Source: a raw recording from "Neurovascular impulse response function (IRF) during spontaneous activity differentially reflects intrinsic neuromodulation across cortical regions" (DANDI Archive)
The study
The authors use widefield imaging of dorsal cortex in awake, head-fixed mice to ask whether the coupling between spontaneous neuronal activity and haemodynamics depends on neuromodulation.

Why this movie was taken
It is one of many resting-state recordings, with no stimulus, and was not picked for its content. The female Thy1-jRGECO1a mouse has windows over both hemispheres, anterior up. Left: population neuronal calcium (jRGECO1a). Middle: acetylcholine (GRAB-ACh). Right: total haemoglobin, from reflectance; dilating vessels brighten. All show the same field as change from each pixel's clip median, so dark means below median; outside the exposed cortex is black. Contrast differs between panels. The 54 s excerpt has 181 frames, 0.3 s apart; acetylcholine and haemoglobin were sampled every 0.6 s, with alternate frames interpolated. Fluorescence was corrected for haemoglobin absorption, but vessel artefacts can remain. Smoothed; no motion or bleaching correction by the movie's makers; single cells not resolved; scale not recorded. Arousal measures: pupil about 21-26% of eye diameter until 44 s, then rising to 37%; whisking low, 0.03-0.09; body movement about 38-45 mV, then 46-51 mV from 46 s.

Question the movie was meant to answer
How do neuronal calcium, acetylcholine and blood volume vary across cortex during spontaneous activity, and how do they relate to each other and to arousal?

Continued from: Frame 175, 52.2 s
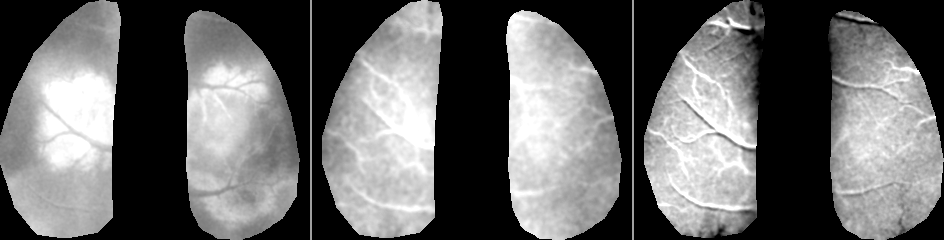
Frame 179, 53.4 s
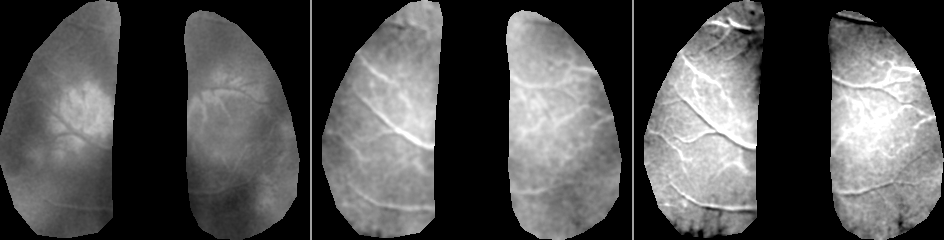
The left medial neurons, probably limb sensorimotor cortex, lose much of their drive, and the long burst collapses while blood volume climbs. The burst is widest at 52.5 s, weakens slightly at 52.8 s and re-intensifies closer to the midline by 53.1 s, as right posterior cortex fades. By 53.4 s only a shrunken left medial patch and a weaker right frontal strip remain active, while posterior cortex is low on both sides. Withdrawn thalamocortical drive, inhibition or adaptation could account for this.

Blood volume dips at 52.8 s, mainly in posterior cortex, and then recovers, while central right cortex and its fine branches fill progressively from 52.5 s. That lag fits neurovascular coupling, but the filling is somewhat stronger on the right although left neurons fired harder, so vascular responses do not simply scale with local calcium. Arterial state or arousal-related dilation may contribute.

Acetylcholine wanes broadly, most in posterior cortex, and keeps its medial focus on both sides. Release may be declining with cortical activity; rising haemoglobin could exaggerate the fall.

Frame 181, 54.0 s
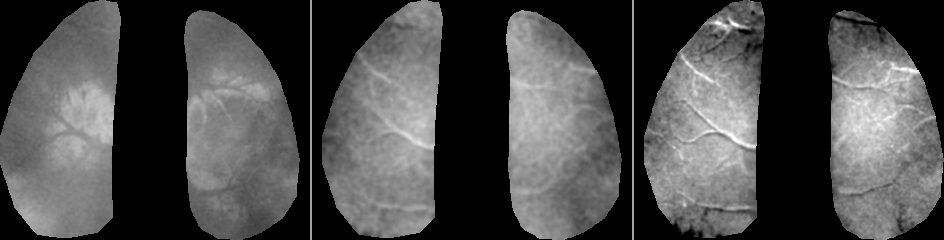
The left medial neurons, probably limb sensorimotor cortex, weaken further and then fire again. Calcium sinks on both sides at 53.7 s, deepest in right posterior cortex, although the left medial patch stays above its median. By 54.0 s that patch is strong on both sides of an overlying vessel, together with the right frontal-lateral strip and midline cortex, while posterior cortex recovers. This same combination returning within 0.3 s again favours shared thalamocortical drive, interrupted by a brief lull, over spread.

Blood volume falls over the same 0.6 s, and the central right branches that had just filled fade. The fall starts too soon to answer the 53.7 s lull, given a lag near a second; the calcium collapse at 53.4 s, shared vasomotion or constriction could contribute. The new burst's vascular response lies beyond the clip.

Acetylcholine declines broadly alongside haemoglobin, so waning release fits better than residual absorption. It still stands about 3% above its median, well above most of the resting period, so it remains raised with arousal while falling from moment to moment.

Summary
Pyramidal-cell populations, driven by recurrent and thalamic input, fire in shifting patterns. Arterioles adjust blood volume more slowly, while basal forebrain axons supply acetylcholine diffusely. From 0 to about 44 s, in quiet rest, the whole sheet rose and fell together about once a second, while posterior cortex tended to alternate with lateral and frontal cortex. Acetylcholine rose and fell with mean calcium. The right posterior burst at 24.6 s was followed by posterior vessel filling near 25.8 s, and frontal firing at 32.4-33.9 s by frontal filling at 34.8 s, as local neurovascular coupling predicts. Most blood-volume change was cortex-wide, pointing to shared vasomotion or neuromodulation as well. A strong medial-posterior burst at 43.5 s preceded the movement increase. As the pupil widened and movement rose, these areas fired longer and harder, with peaks near 48.3 and 52.2 s and brief lulls. Acetylcholine climbed beyond its resting range, peaked at 52.2 s and was still raised at 54.0 s. Blood volume first dropped, then arterial trees filled by 50.4 s, while frontal cortex stayed low.

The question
The movie answers this partly. Calcium varies most by area: at rest about 60% of its variance is shared across cortex, against nearly 90% for both acetylcholine and blood volume. Once the shared part is removed, blood volume follows local calcium by 0.6-1.2 s, a modest correlation of about 0.3 that also appears in another recording of this mouse and in a second mouse. The shared part of blood volume does not follow mean calcium here. In other work such a global component tracks pupil (PMC4922613). Acetylcholine tracks mean calcium without measurable delay (correlation 0.7 at rest), by far more than stray jRGECO1a light should give (3-9%, PMC11177117). It correlates positively with haemoglobin, so uncorrected absorption is not its main source, but overcorrection remains possible. Calcium and acetylcholine both follow pupil, most clearly after 44 s. One arousal episode, motion and imperfect correction prevent testing whether acetylcholine changes the coupling.

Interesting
First, cortex-wide bursts, strongest in left medial, right frontal-lateral, right midline and posterior cortex, recurred (8.7, 16.5, 43.5, 50.7, 54.0 s), often igniting within 0.3 s, whereas at 39.0-39.9 s activity swept from lateral to medial cortex. Shared thalamocortical or callosal drive may cause the first and corticocortical spread the second. I am confident in the patterns but unsure of the cause, and left-right differences could reflect window or expression. Faster imaging with thalamic or callosal silencing, plus limb tracking, would test it.

Second, strongly active areas often fell below their median within about 0.6-1.8 s (right lateral cortex, 39.3 to 39.9 s; right posterior cortex, 9.0 to 10.8 and 43.8 to 44.7 s). Inhibition, adaptation or withdrawn drive could do this. I am fairly confident in the pattern, not the mechanism; interneuron imaging and membrane-potential recordings could separate these.

Third, blood volume dropped broadly and large veins darkened as movement and firing rose (48.0-49.2 s), before arterial filling. Draining veins do lose haemoglobin at locomotion onset in other mice (PMC11931294), so pressure or constriction could contribute, but the paired vessel edges strengthened at the same time, making motion a serious alternative. My confidence is low. Motion-corrected two-photon vessel diameters, adrenergic blockade and pressure recording would distinguish them.

